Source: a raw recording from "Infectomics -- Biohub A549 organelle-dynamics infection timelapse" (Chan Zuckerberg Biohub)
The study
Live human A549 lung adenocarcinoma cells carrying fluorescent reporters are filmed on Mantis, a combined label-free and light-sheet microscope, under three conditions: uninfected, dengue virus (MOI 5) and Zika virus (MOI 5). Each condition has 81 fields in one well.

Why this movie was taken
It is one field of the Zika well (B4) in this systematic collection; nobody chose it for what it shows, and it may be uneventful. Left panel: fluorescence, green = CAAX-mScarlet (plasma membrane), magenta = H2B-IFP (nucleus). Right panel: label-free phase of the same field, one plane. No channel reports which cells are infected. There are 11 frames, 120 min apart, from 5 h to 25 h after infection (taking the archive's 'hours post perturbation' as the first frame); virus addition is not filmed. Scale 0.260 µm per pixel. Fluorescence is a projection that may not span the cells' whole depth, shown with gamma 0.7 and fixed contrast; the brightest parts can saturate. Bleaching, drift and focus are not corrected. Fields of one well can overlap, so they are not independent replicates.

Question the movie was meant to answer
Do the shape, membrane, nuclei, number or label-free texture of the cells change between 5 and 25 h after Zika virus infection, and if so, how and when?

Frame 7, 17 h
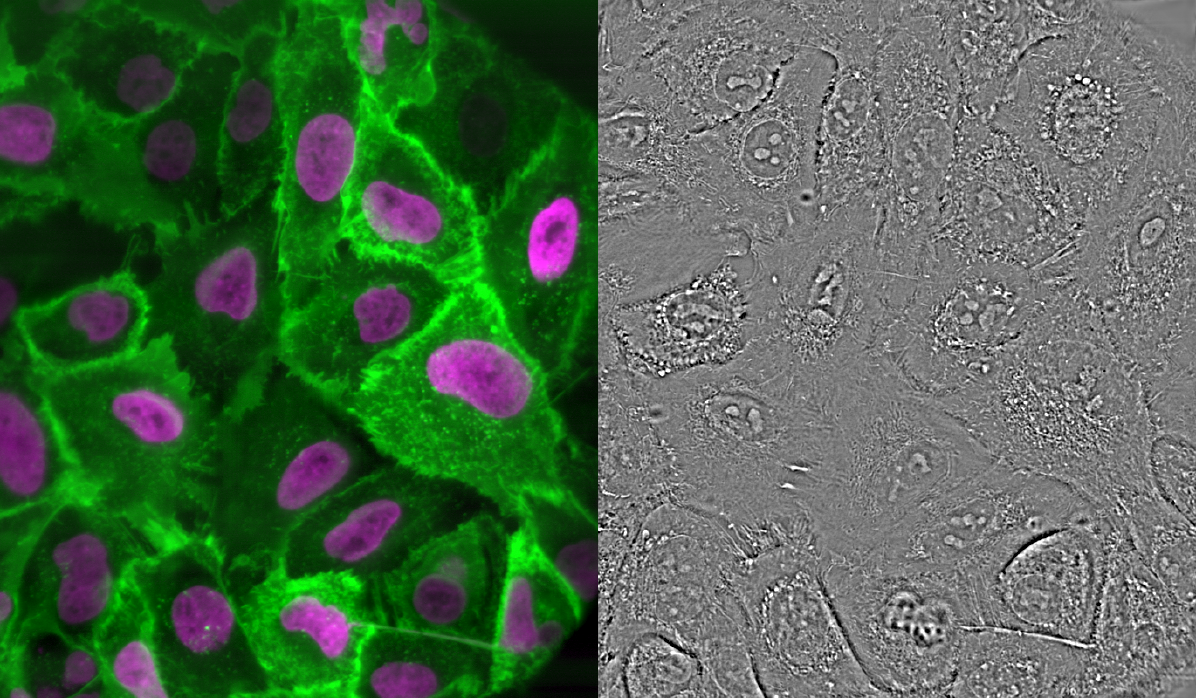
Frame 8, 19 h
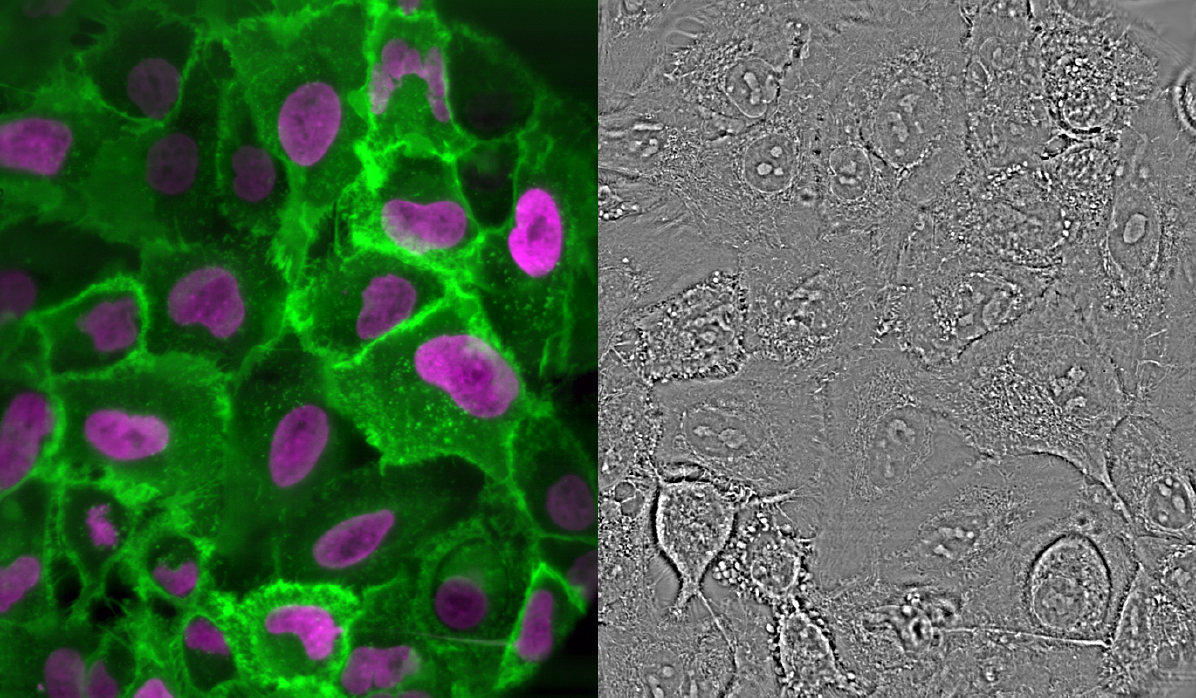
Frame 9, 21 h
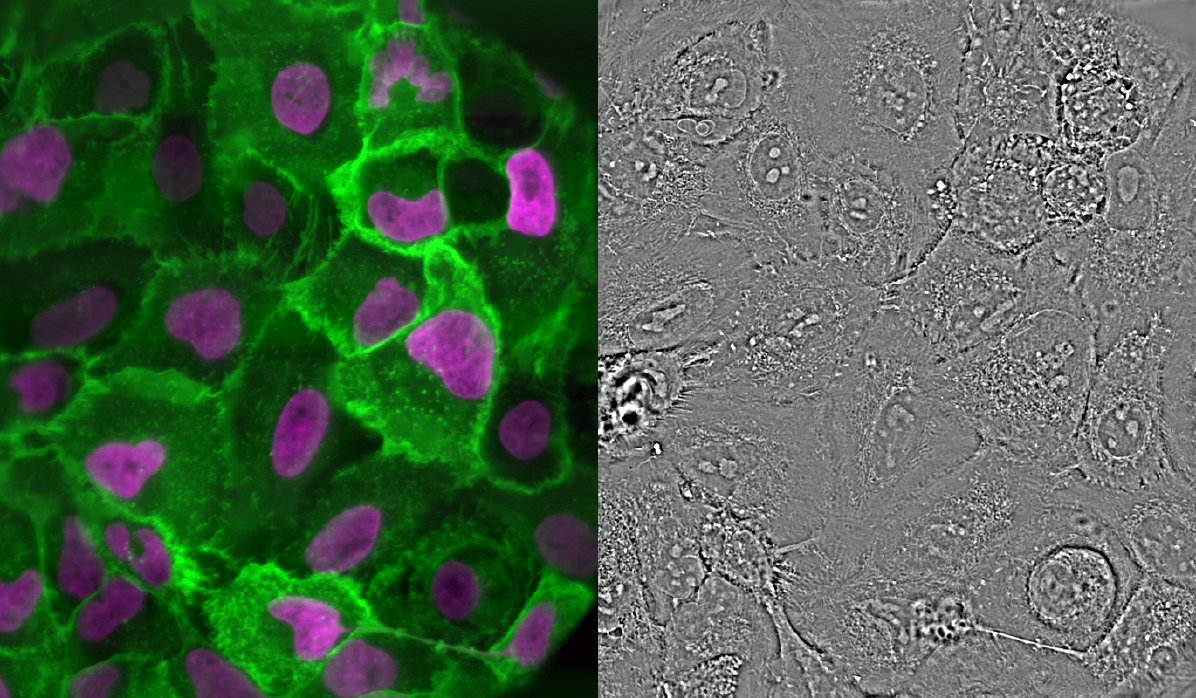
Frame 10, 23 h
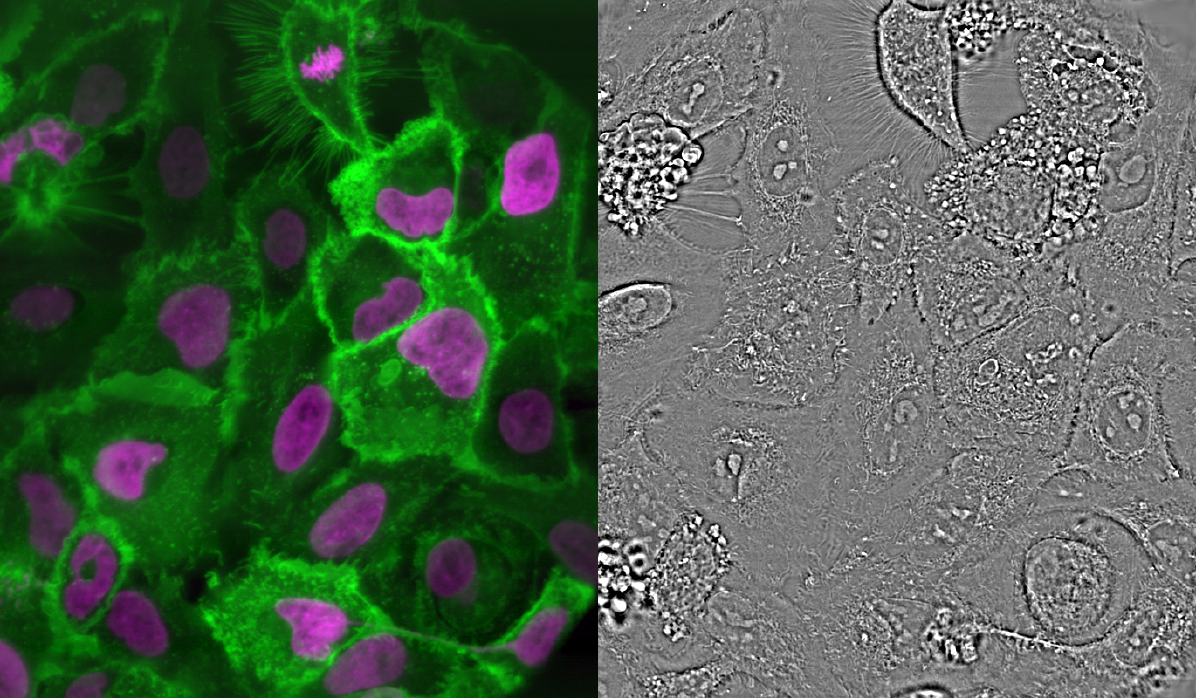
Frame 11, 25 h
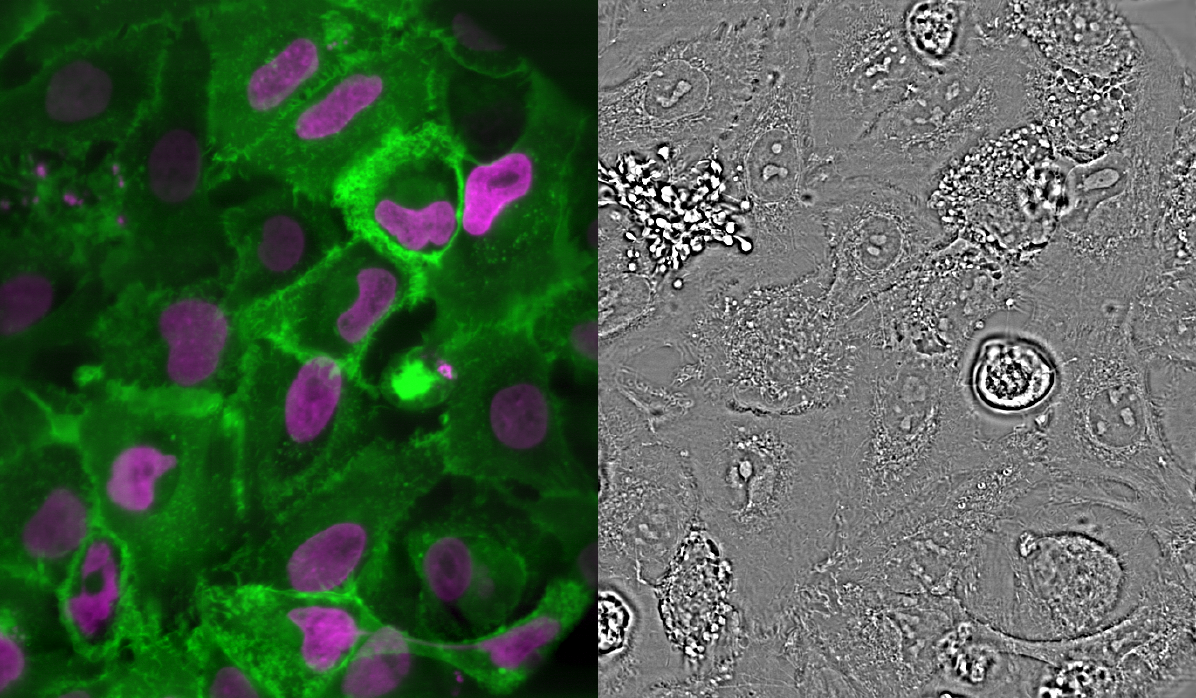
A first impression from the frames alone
Granule-rich cells divide, but one daughter of each pair then fails to respread. Frames: two pairs of small granular cells appear at 19 h. Near the upper border one member rounds at 21 h, shrinks to a sliver by 23 h and is a clump without clear H2B at 25 h. In the lower sheet one probable daughter stays contracted and granular to 25 h. Early pairs at 7-9 h respread within one interval. Inference: infected or stressed cells may still complete mitosis but not re-adhere or survive afterward, so damage is revealed on mitotic exit and can differ between sisters. There are only two pairs, and the daughter identities are probable rather than certain.

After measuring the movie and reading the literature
Granular cells divided; two daughters stayed small or died
In one Zika-well field, two granular-looking cells each divided; of their four daughters one died, one stayed small, one spread and one could not be scored, while smooth cells spread normally after dividing, but neighbours not seen to divide also contracted or died, so division is probably not the cause.

Two mothers in one field carry this finding, and no channel shows whether they were infected. No other movie opened had a granular mother, so the link between granularity and outcome could not be tested again.

What is seen is solid at the level of single cells. Near the upper border a faintly labelled cell gathers granules at 17 h and is two cells at 19 h; one daughter has patchy chromatin at 21 h, a remnant at 23 h and only a refractile clump at 25 h. Its sister stays granular but could not be outlined. In the lower sheet a granular cell gives two matched nuclei at 19 h. One daughter remains at 270-407 um2 for 6 h while its nucleus becomes a ring; the probable sister has spread by 21 h, still linked to it by a process, then leaves the field. So two of four daughters failed, not one in each pair by clear contrast.

The control holds: 16 daughters of other divisions, outlined the same way, reached 609-1117 um2. One uninfected daughter began at 344 but reached 621 in two hours; one Zika-well value of 378 was discounted because the outline cuts through the cell. In the same field, smooth cells dividing at 19 and 23 h gave daughters that spread.

Both failing families were more granular before dividing (phase SD 45 and 42, against 27-36 in eight other mothers). But this texture is not specific: it appears in the main field from 5 h, in some uninfected cells, and in uninfected daughters that respread. It may partly be preparation for mitosis.

Mitosis is probably not the cause. A neighbouring cell with no seen division shrank from 947 to 677 um2 as its granularity doubled, and another fragmented by 25 h. At 25 h granular nuclei were commoner in three Zika fields (16/47) than in two uninfected ones (3/36), though dengue had 0/8 and fields of a well are not independent. A late cytopathic change that catches some cells around division fits best; that the virus drives it is inference.

A projection or single phase plane could blur sizes and granules, but not create two matched daughter nuclei.

Death of daughters after division is already filmed in Zika-infected neural progenitors (PMC5180086), and A549 rounding near 24 h is known (PMC9431523). What remains new is a lead: a label-free state before mitosis that might foretell poor spreading. It needs every field, finer sampling and an end-point viral stain.

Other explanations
1) Mitosis triggers or reveals the damage (first reader), about 15%. For: abrupt change at 17-19 h. Against: two neighbours with no seen division do the same; granularity precedes division. 2) Missegregation or nuclear deformation regardless of virus, about 10%. For: ring nucleus; H2B thread from a 9 h division; lobed nuclei in uninfected fields too. Against: no failure followed in the eight uninfected or dengue divisions. 3) Crowding or engulfment of the upper lost daughter, about 8%. For: wedged between neighbours, its clump lies beside the kidney-nucleus cell. Against: the lower contracted daughter lay beside gaps. 4) Chance or ordinary variation in spreading with granular rounding, about 5%. For: two mothers, post hoc; one uninfected daughter began at 344 um2. Against: that one reached 621 in 2 h, daughter 1 stayed at or below 407 for 6 h. 5) Projection, focus or phototoxicity, about 2%. A projection that misses depth could hide dim H2B or blur a footprint, and a single phase plane could exaggerate granules; it would not make one cell into two matched nuclei, nor keep a cell small in both channels for 6 h.

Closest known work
Nearest, PMC5180086 (opened in passages): Zika-infected human neural progenitors with H2B-mCherry filmed every 10 min, 24-72 h; death of progeny after division, loss of one progeny, bipolar division followed by death in interphase; abnormal mitoses more frequent than in mock. Same: daughters dying after division under Zika. Differs: neural progenitors, later times, no spreading or label-free state before mitosis in the passages read. PMC9093132 (opened in passages): mitotic catastrophe and grossly abnormal nuclei from 12 hpi in progenitors, less in U-2 OS. Differs: no sister fates in the passages read. PMC9431523 (opened in passages): Zika-infected A549 impedance falls from about 24 hpi with rounding; same cell line, population level, no division. PMC5303270 (not opened, abstract): centriolar foci and spindle positioning in Zika-infected HeLa, RPE-1 and others. Left as new: only the possible link between a granular phase texture before mitosis and poor spreading afterwards, seen in two mothers.

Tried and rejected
My first version counted the upper survivor as a failure (3 of 4); withdrawn, because its outline leaks. It also misstated the comparison mothers; they are Zika-well 4, uninfected 3, dengue 1, range 26.7-35.6. Footprints for field-edge cells, and outlines that leak or cut through a cell, were not used. Automatic nuclear segmentation failed on the faint upper pair. Whole-frame granularity was rejected, since it rises in uninfected fields too. Post-mitotic granularity alone was rejected, since normal mitotic and early daughter cells reach 45-53. No significance test: post hoc, one field.

